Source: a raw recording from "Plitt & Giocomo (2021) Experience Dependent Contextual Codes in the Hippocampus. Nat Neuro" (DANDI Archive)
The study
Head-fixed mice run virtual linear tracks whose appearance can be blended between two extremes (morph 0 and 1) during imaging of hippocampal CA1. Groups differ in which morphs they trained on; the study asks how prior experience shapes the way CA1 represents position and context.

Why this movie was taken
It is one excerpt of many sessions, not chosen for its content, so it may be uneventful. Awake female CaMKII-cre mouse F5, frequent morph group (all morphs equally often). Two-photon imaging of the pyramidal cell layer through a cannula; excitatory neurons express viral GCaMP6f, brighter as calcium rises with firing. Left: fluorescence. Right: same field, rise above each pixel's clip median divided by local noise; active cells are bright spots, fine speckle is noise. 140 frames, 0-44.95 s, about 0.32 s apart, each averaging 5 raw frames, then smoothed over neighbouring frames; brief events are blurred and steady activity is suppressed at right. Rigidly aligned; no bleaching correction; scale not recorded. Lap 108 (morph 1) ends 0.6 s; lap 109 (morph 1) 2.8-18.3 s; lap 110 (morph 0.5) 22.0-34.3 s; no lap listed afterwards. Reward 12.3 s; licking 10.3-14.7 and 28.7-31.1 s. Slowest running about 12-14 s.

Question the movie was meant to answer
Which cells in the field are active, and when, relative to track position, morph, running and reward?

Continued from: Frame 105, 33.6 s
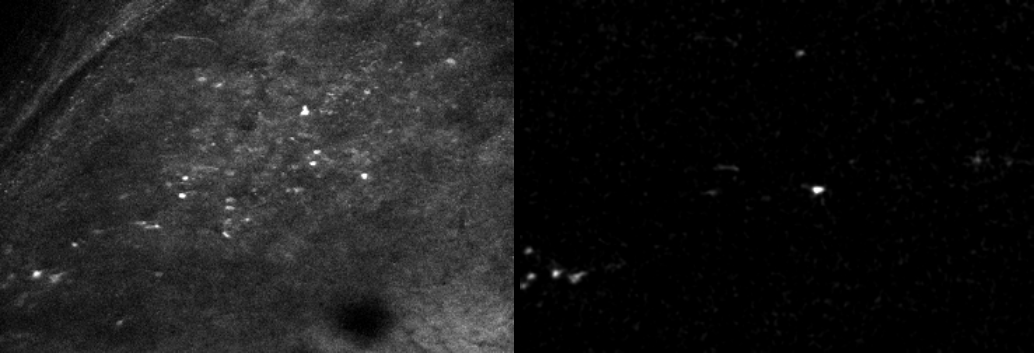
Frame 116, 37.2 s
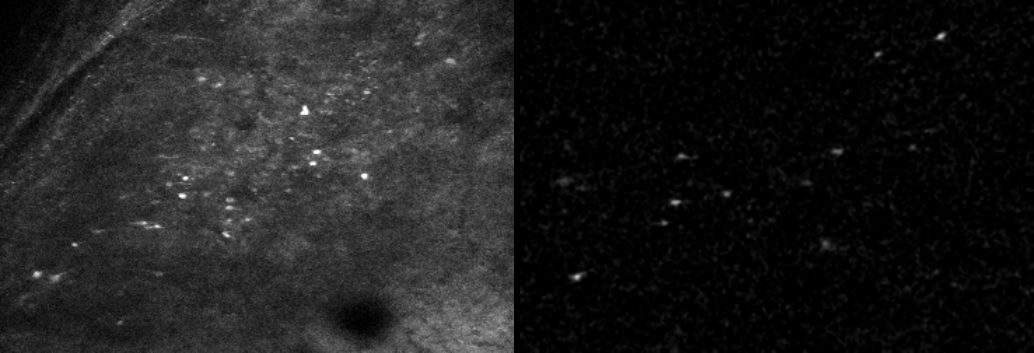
CA1 goes almost quiet as lap 110 (morph 0.5) ends at 34.3 s, then starts a new sequence with no lap listed, although the mouse keeps running at about 45-55 cm/s. The mid-field neuron drops to a weak soma by 34.3 s and is undetectable by 34.9 s, as expected after one short burst, while the left-edge cells fade over the next second or so.

The neighbour of the lower-left neuron dims by 34.9 s but surges from 35.6 s, with a short process lit by 35.9 s. It must have fired again, so a single narrow field on the track would not explain it. A right-hand neuron, faint at 35.6 s, fires strongly with its process at 35.9-36.5 s, and an upper-right cell joins by 36.5 s. The right-hand neuron is only a trace at 37.2 s, when several weaker cells appear together, mostly on the left.

Running, distance run or elapsed time could drive this. A ripple is an unlikely cause of the last group, because ripples belong mainly to immobility, sleep and consummatory behaviour (PMC5263253), though stronger speckle urges caution.

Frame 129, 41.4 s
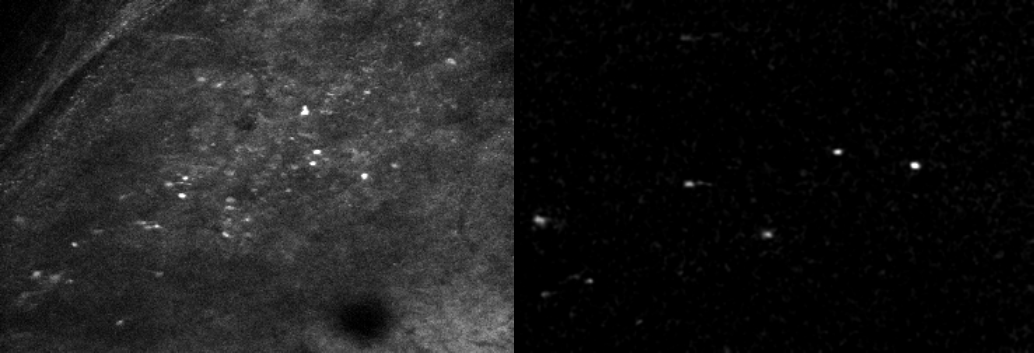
CA1 ends a weak, near-synchronous event and returns to handing firing from cell to cell, with no lap listed and the mouse still running at about 40-45 cm/s. The mostly left-sided group strengthens until 37.8 s, then largely fades by 38.5 s. At least four of its cells belong to the second wave that followed lick onset on lap 110, and they again rise within about a second of one another. This set therefore fires together without a listed lick bout or reward, probably through shared input; running makes a ripple unlikely.

An upper-right neuron is strong at 38.5 s, an upper mid-field one at 39.1-39.5 s, another upper-right cell at 40.1 s, and a right-hand cell at 40.7-41.4 s. Such ordered turnover resembles laps 109 and 110, so distance run, time or an unlisted lap could drive it.

The lower-left cell that surged at 35.6 s lasts beyond 40 s, so it probably fired repeatedly; its neighbour peaks at 40.4 s with a process lit. The lower-left cell that stayed lit after reward on lap 109 fires again, peaking at 38.8-39.1 s with no reward listed, so reward is not required.

By 41.4 s new left-hand cells join, and a mid-field cell that is persistently bright in raw fluorescence rises again, showing that high baseline brightness does not mean a cell is silent.

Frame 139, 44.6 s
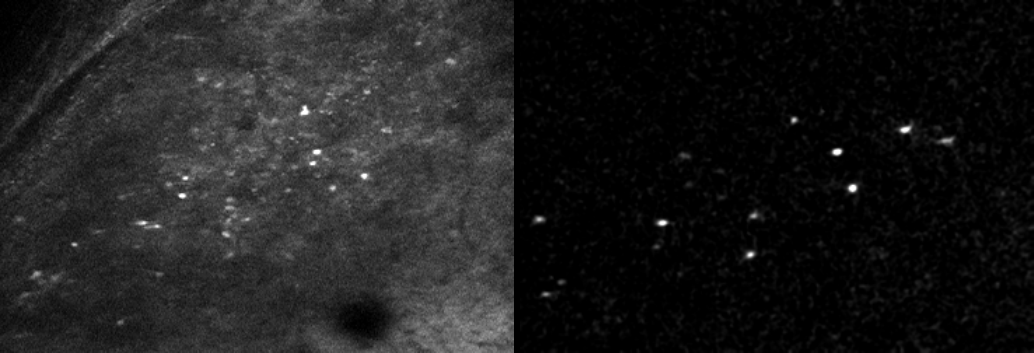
CA1 keeps handing activity between small groups with no lap listed, then recruits several cells almost together as the clip nears its end. The right-hand neuron is nearly gone by 42.0 s while the left-edge neuron peaks with its process and then declines slowly. The persistently bright mid-field cell stays active from 41.4 to 44.6 s, too long for one brief burst, so it probably kept firing.

Between 43.0 and 43.7 s two left-hand neurons and a lower-left pair become strong, several with processes lit, probably by back-propagating spikes. One of the pair had been faintly lit near 41 s, so it fired again. The other, both left-hand neurons and a weaker cell above left belong to the set that fired together after lick onset on lap 110 and again near 37.8 s. This third joint appearance points to a recurring co-active group, although no licking is listed and the mouse is still running.

These signals weaken by 44.6 s, when two upper-right cells, one right of mid-field and one lower, near the centre, light up. The stronger ones also appear in raw fluorescence, so they are not just speckle. Distance run, an unlisted lap or shared input remain possible; a ripple is unlikely while the mouse runs.

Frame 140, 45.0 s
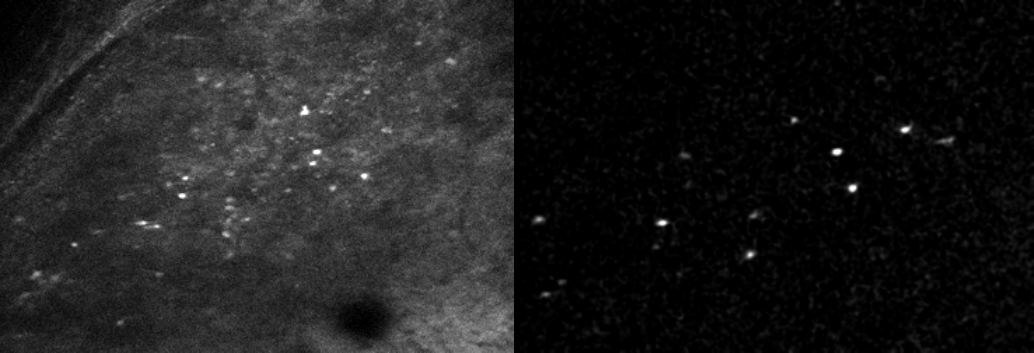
CA1 keeps the same small group of cells lit as the clip ends, and no new cell joins. The neuron right of mid-field and the persistently bright mid-field cell stay almost as bright as at 44.6 s, as does the left-hand soma. The upper-right pair weakens slightly, its elongated member more clearly, and several fainter cells also dim. This fits firing that has eased in some cells while calcium is still being cleared, but one 0.32 s step is shorter than the indicator's decay and smoothing makes neighbouring frames alike, so continued spiking in the bright cells cannot be confirmed.

Across the clip, small groups of cells took turns, with larger groups near both lick onsets and one set of left-hand cells firing together three times. A few cells, such as the upper-right one near 290 cm, fired at similar positions on both laps, but most cells active on one complete lap were not active on the other. With one lap of each morph, the movie cannot show whether that reflects the morph or ordinary lap-to-lap variability.

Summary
CA1 pyramidal neurons fire in bursts. Calcium enters with their spikes and GCaMP6f brightens, then fades over roughly a second as calcium is cleared. In this movie the active set was usually small and kept changing. Most of one group faded as lap 108 ended (0-1.6 s), and others took turns through lap 109 up to about 290 cm (3.2-9.7 s). A larger group joined after lick onset (11.0-11.3 s) and a partly new one around reward (12.3-12.6 s). Only two or three cells were active from about 17 s, while the mouse ran fast to the lap's end, until shortly before lap 110. Lap 110 (morph 0.5) began with a start-of-lap neuron (22.3 s), followed by a burst and a sparser sequence, a larger group around lick onset (28.5-29.4 s) and strong cells after licking (31.7 s). With no lap listed, the mouse kept running and firing continued in both successive and grouped form. Some neurons lit somata and processes together, probably through back-propagating spikes; others stayed lit for seconds, probably through repeated firing.

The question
The movie answers this partly. It shows which cells were active and when, with larger groups near both lick onsets. Matching sites across laps, an upper-right cell fired near 290 cm on both morphs, a right-hand cell near 305-330 cm with and without a listed reward, and a left-edge cell at or just after all three lap ends. Other cells changed position or fired on one lap only: of 109 sites, 30 were active on lap 109 and 42 on lap 110, with 10 on both, no more than chance. Single laps from another recording of this mouse overlapped just as little, so this need not mean that the map switched. Some cells rose before licking or reward, so those events did not trigger them. Position, elapsed time and speed remain tangled.

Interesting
1. At least four left-hand cells fired together three times: after lick onset on lap 110 (29-31 s), and at 37-38 s and 43-44 s, with no lap or licking listed. They may share input or mark a recurring position or state. I am fairly sure the sites recur together; steady background landmarks argue against a focus shift, and running argues against a ripple. Their traces over the whole session, modelled with position, distance run and licking, would test the meaning.

2. In several neurons, processes lost signal before somata. Normalised to its own peak, the branching neuron's main process was at about 15% by 2.9 s, its soma about 80%; in the mid-field neuron they were about 18% and 40% at 7.8 s. Faster clearance in thin dendrites or failing spike back-propagation could explain it. The pattern is clear, the mechanism uncertain. Faster, higher-magnification imaging of soma and dendrite together would help.

3. Of two lower-left cells lit around reward, one faded by 17.8 s while the other re-brightened, lasted to 20.4 s and fired again at 38.5-40.7 s with no reward listed. It may follow behavioural state more than reward. My confidence is low, from one reward. Comparing rewarded, omitted and relocated-reward laps would test it.

